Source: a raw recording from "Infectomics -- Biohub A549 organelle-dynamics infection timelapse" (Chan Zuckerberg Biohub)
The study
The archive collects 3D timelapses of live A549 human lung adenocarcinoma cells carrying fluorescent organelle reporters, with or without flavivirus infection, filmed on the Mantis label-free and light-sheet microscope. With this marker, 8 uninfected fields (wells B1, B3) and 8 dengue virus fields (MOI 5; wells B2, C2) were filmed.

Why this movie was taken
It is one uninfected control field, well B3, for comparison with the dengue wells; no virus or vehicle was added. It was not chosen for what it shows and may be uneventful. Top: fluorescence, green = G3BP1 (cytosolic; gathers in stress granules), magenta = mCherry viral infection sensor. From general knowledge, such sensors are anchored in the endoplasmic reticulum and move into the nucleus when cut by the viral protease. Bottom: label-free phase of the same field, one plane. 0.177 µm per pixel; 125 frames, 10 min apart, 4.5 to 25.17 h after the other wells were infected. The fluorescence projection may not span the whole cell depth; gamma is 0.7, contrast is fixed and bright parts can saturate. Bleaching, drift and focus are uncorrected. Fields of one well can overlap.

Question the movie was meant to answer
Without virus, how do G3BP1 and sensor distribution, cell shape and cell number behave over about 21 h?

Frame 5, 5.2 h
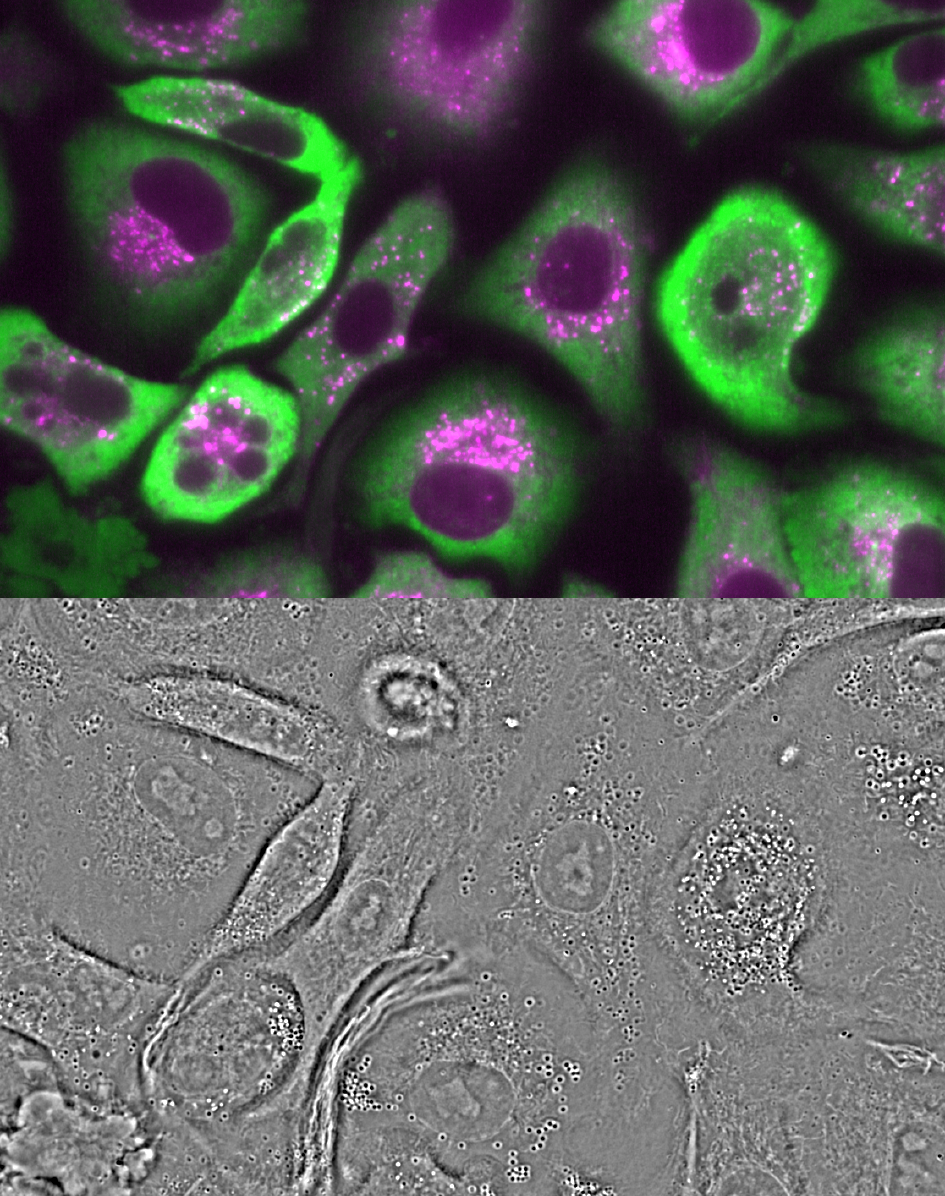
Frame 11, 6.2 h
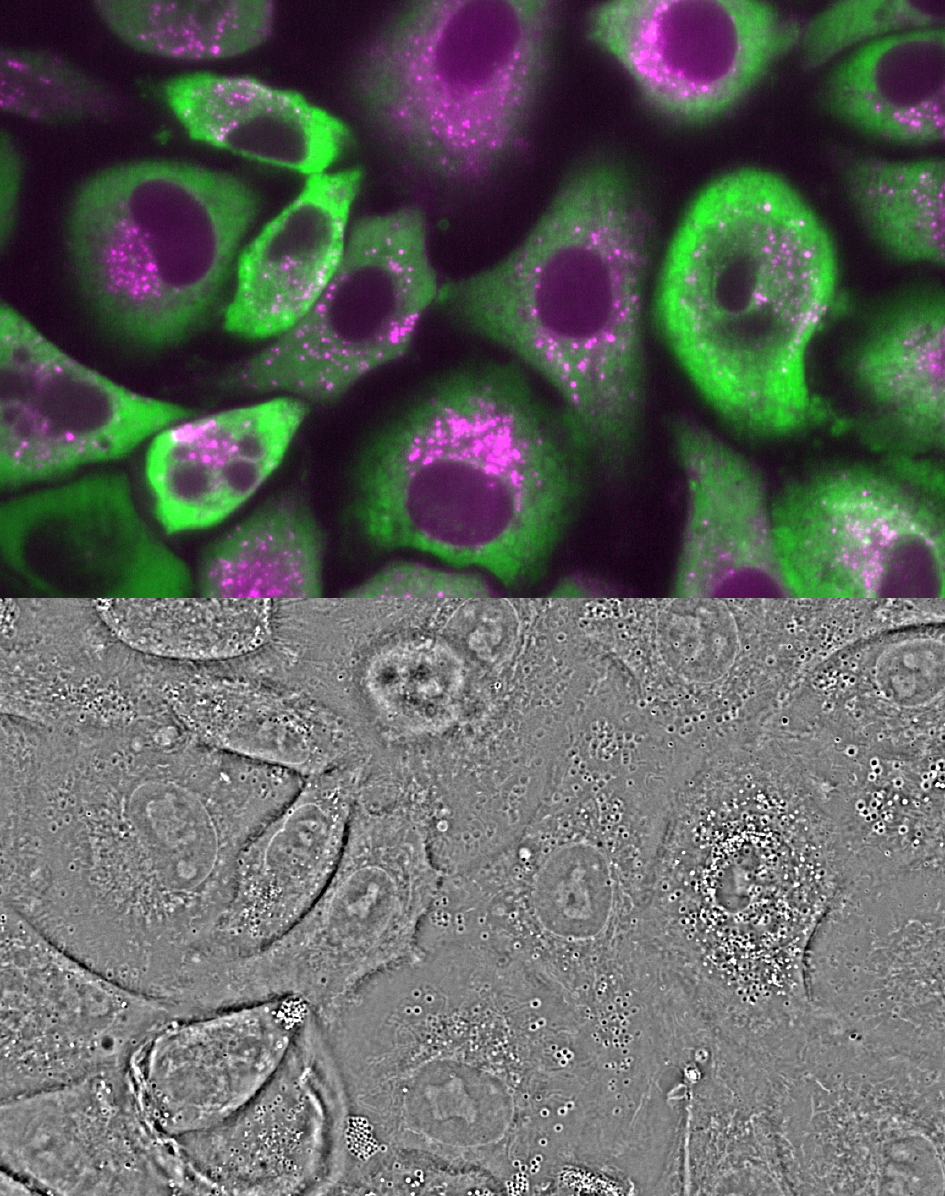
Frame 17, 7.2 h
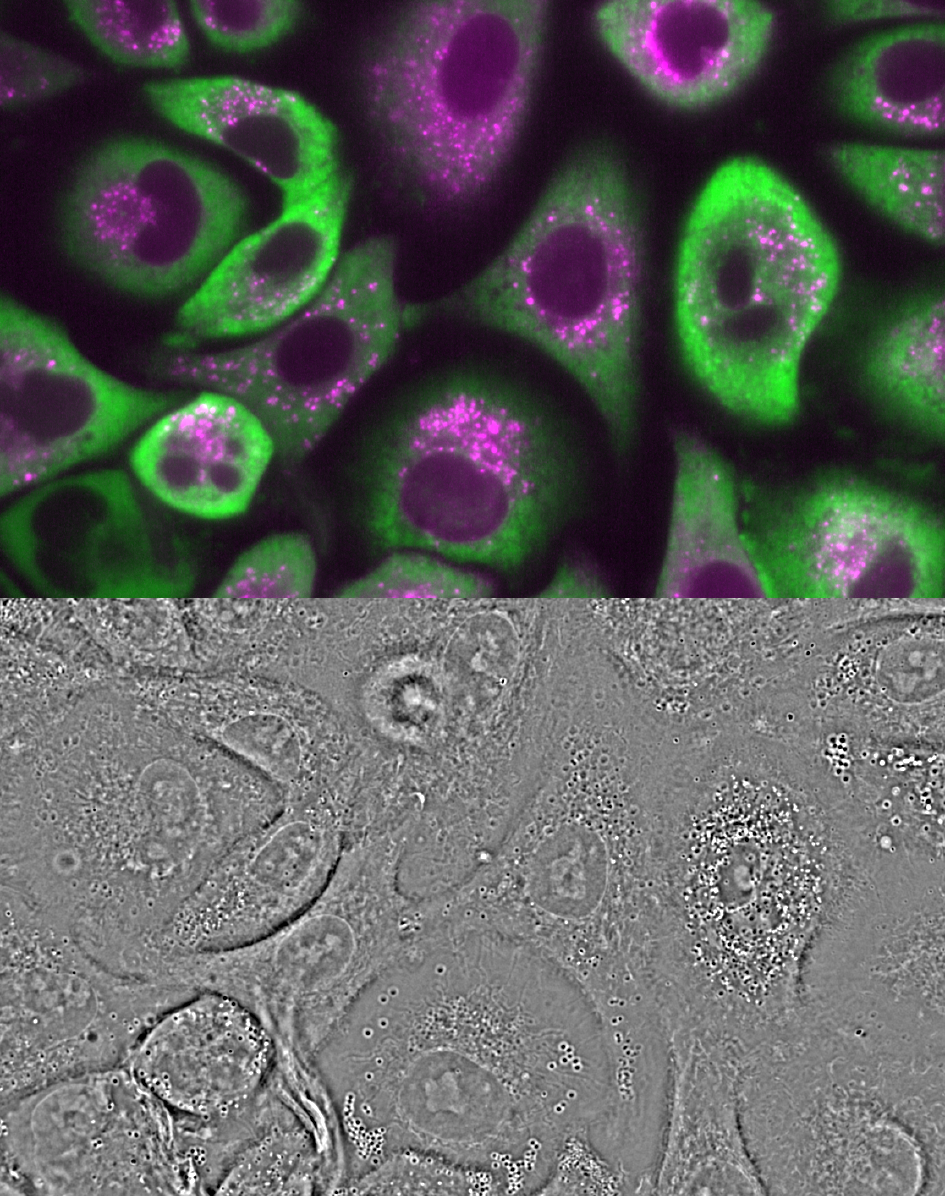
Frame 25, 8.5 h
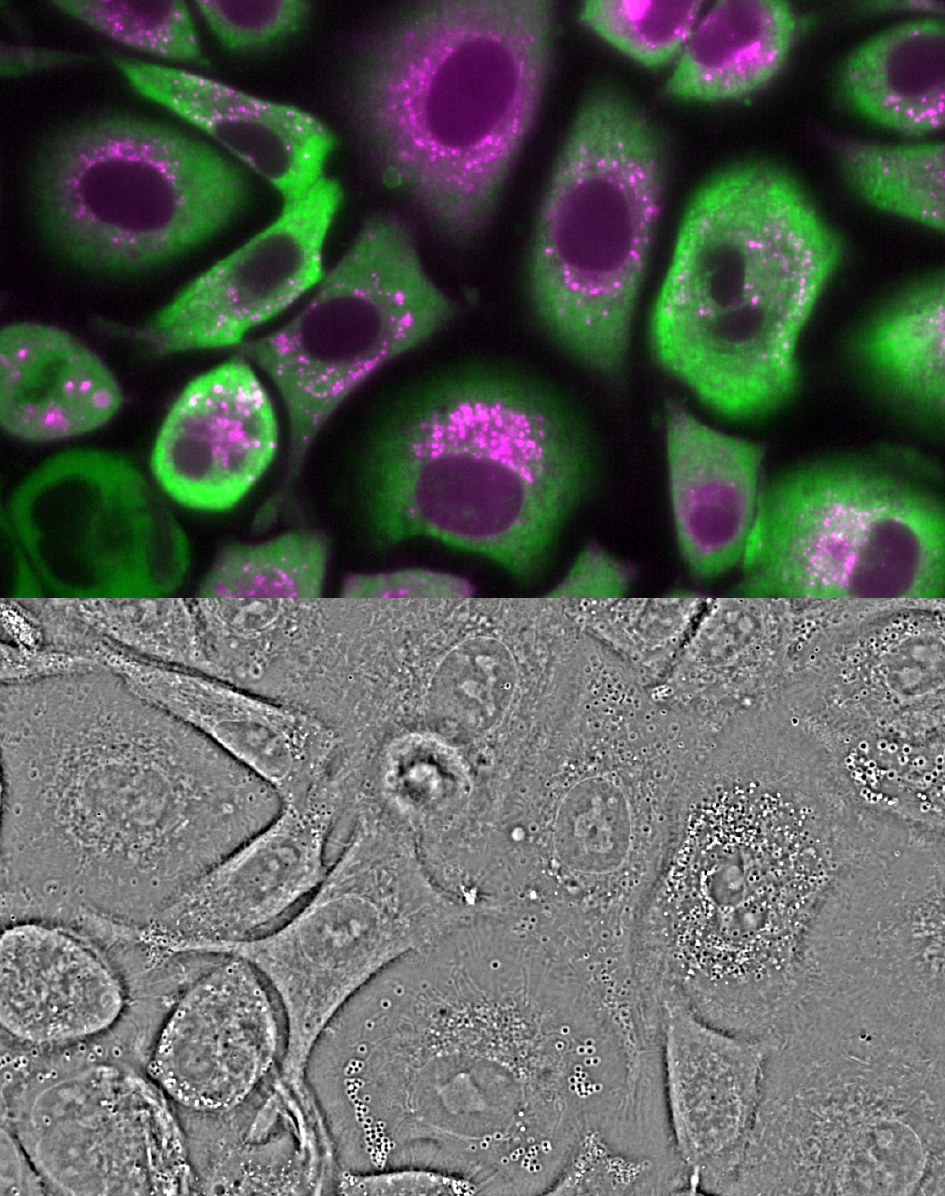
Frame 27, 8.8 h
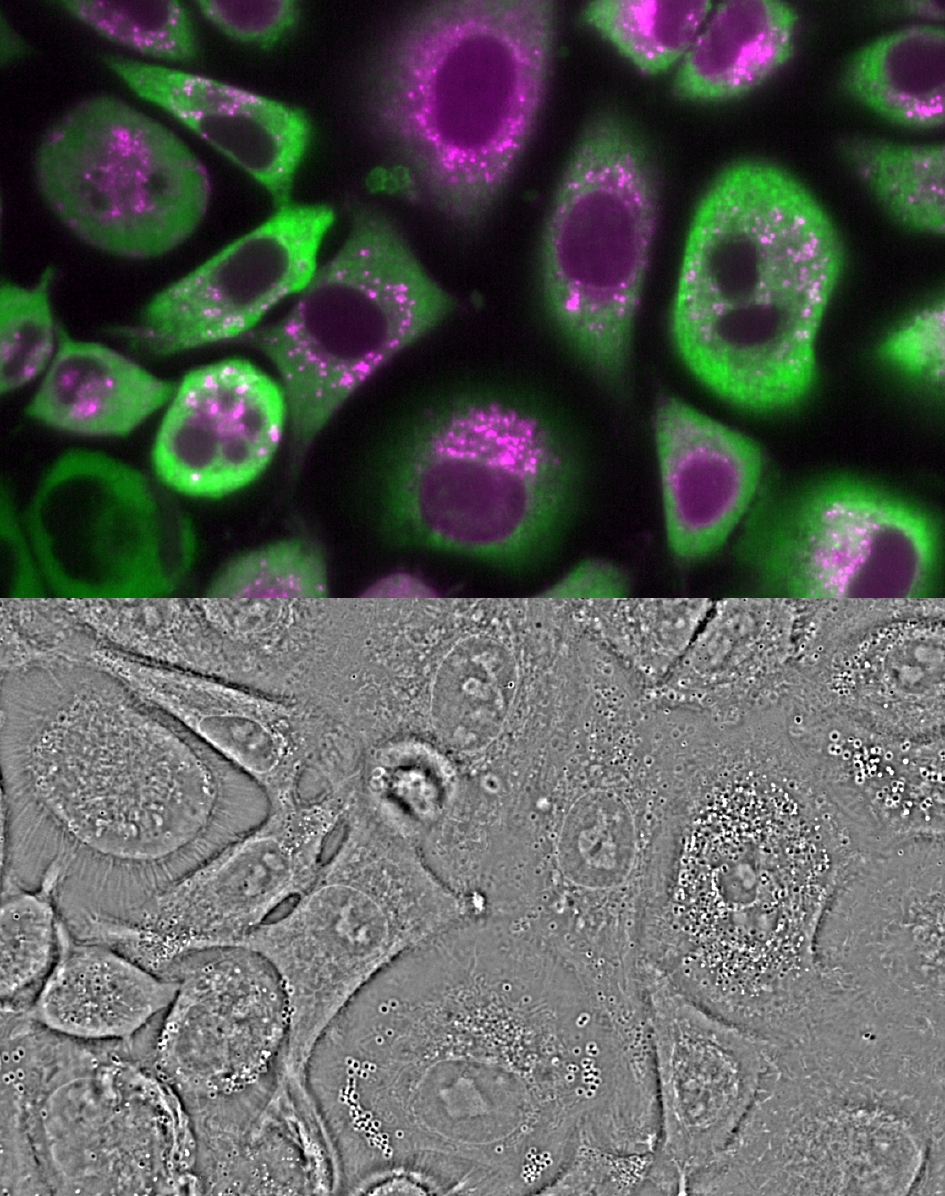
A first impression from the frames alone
Corner cell shows a crescent or ring-shaped nucleus after its rapid mitosis, later an oval one. Seen: after rounding and blebbing near 5 h, only one spreading cell is clear. From about 8.5 h its G3BP1-free area looks like a ring or horseshoe around a G3BP1-containing centre, plainest at 9-15 h. By 22-25 h it is closer to an ordinary oval. The notes record barrier recovery but not this shape. Established: ring-shaped and lobed nuclei can form when chromosomes decondense in a curved array after abnormal spindle function or slippage. Inference: the cell may have left mitosis without a normal division and then slowly remodelled its nucleus. A deep nuclear groove or overlying cytoplasm could look the same.

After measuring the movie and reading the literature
Newborn cell's nucleus is bent, then rounds
After what was probably a completed division, one uninfected cell's nucleus was bent into a crescent and took about 16 hours to become oval; a clear bend also followed 3 of 10 other divisions examined in the same well.

Untested first: DNA content, centrosome and Golgi position, true depth of the bay, and the whole sister. No marker, z-stack or overlapping field was available. The count below also speaks against calling the shape typical.

What is there. In this one cell, rounding (frames 1-4) and blebbing (frame 5) are followed by a crescent nucleus from frame 7. Solidity falls to 0.79-0.86 at frames 56-72 and is 0.96-0.97 from frame 104, with ups and downs between, including 0.95 at frame 84 and 0.88 at 96. Phase shows nucleoli on the convex side and granules in the bay. The bay opens to one side throughout, so a ring is not supported. The projection may exaggerate or hide a notch; single-plane phase argues against a pure projection effect but does not exclude cytoplasm over the nucleus.

Did it divide? Probably. A line appears at frame 5 and is a full gap by frame 6. Beyond it is a cell with its own nucleus, similar G3BP1 and no sensor. The corner patch is the only sensor-negative cytoplasm found at frames 30 and 50. Mitosis lasted about 40 minutes, unlike slippage after long arrest. Sisterhood is inferred: the neighbour is cropped.

Is it special? I scored 11 divisions in three fields of well B3 by eye. A clear indentation of about an hour or more followed 4 of 11: this cell, G, and one pair in each of the other fields. It was mild or brief in 3 and not clear in 4. So it recurs after ordinary divisions but is a minority outcome, and G was still bean-shaped at frame 91. In one pair, sensor puncta fill both bays, which suggests, without proving, that the bay is the organelle-rich side of the daughter. The corner cell is the slowest of those seen to round, about 16 h, with the largest accepted nucleus of its frame at the end, 205 um2. Separate dark holes in the mother at frame 1 leave an already abnormal or polyploid mother open. Surface folds touching the bay until about frame 78 may have prolonged it.

Literature. The nearest paper opened, PMC7072206, describes nuclei wrapped around centrosome and Golgi after apparently normal divisions under TPX2 overexpression; PMC12669695 describes chromosomes bending around poles after Aurora A loss. The record is silent. What is left as new is the slow resolution in one unperturbed cell.

Verdict: crescent confirmed; ring and failed division not supported; an extreme case of a known kind of post-mitotic nuclear shape.

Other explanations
1. Exit without division or slippage (about 7%). For: large nucleus; only one cell fully in view. Against: cleft at the right moment, matching neighbour, about 40 min. In PMC7072206 cells that failed division stayed >150 min in a prometaphase-like state.
2. Completed but abnormal division, or an already polyploid or multinucleate mother (about 30%, overlaps the best reading). For: two separate round holes, perhaps a third at the edge, at frame 1; nucleus about 200 um2; most divisions do not give this. Against: flat area is not DNA content; nuclei of 185 and 197 um2 exist elsewhere. Needs a DNA marker; untested.
3. Fold, overlap or projection mimicking the whole notch (about 10%). For: phase folds abut the bay at frames 20-78 and the outline is more regular (0.95) at 84 after they go. Against: crescent at frames 7-10, notch back at 92-96. Pressing by the folds could have prolonged it.
4. True toroid (about 3%): open bay in every frame viewed.

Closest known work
Nearest opened: PMC7072206 (passages). TPX2 overexpression in RPE-1 gives doughnut nuclei at mitotic exit with centrosomes and Golgi in the hole, mostly one centrosome each, so daughters of an apparently normal division. Same: post-mitotic nucleus around organelle-rich cytoplasm without failed division. Differs: closed ring, overexpression, other cell line; here an open bay in unperturbed A549 that resolves.
PMC12669695 (passages): Aurora A inhibition or depletion bends segregated chromosomes around NuMA-rich poles, nuclear shape measured by solidity. Differs: HeLa, drug or siRNA.
PMC7290758 (abstract only): compact Golgi in G1. PMC4350100 (abstract only): lobulated nuclei after YB-1 knockdown. Verstraeten 2011 (citation only): donut nuclei with farnesylation inhibitors.
Left as new: only the slow (about 16 h) resolution in one unperturbed A549 cell, for which no description was found.

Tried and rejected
Overlap search with B3_001000 and B3_000000: no consistent shift. Circle fit of the mitotic cell for volume: radii 51-65 px with shifting centres, unusable. Automated comparator tracking: leaks into the bay, lost cells, and switched between sisters in B3_000000; images used for that pair. Sensor-negative search at frames 10-20 also flagged patches elsewhere, because the red black point was raised; frames 80 and 120 flagged only the corner. First-draft claim that such bending is simply what daughters do: rejected by the count in checks. Claim that larger nuclei round more slowly: dropped, n too small. Searches for crescent nuclei in control early G1: none found.

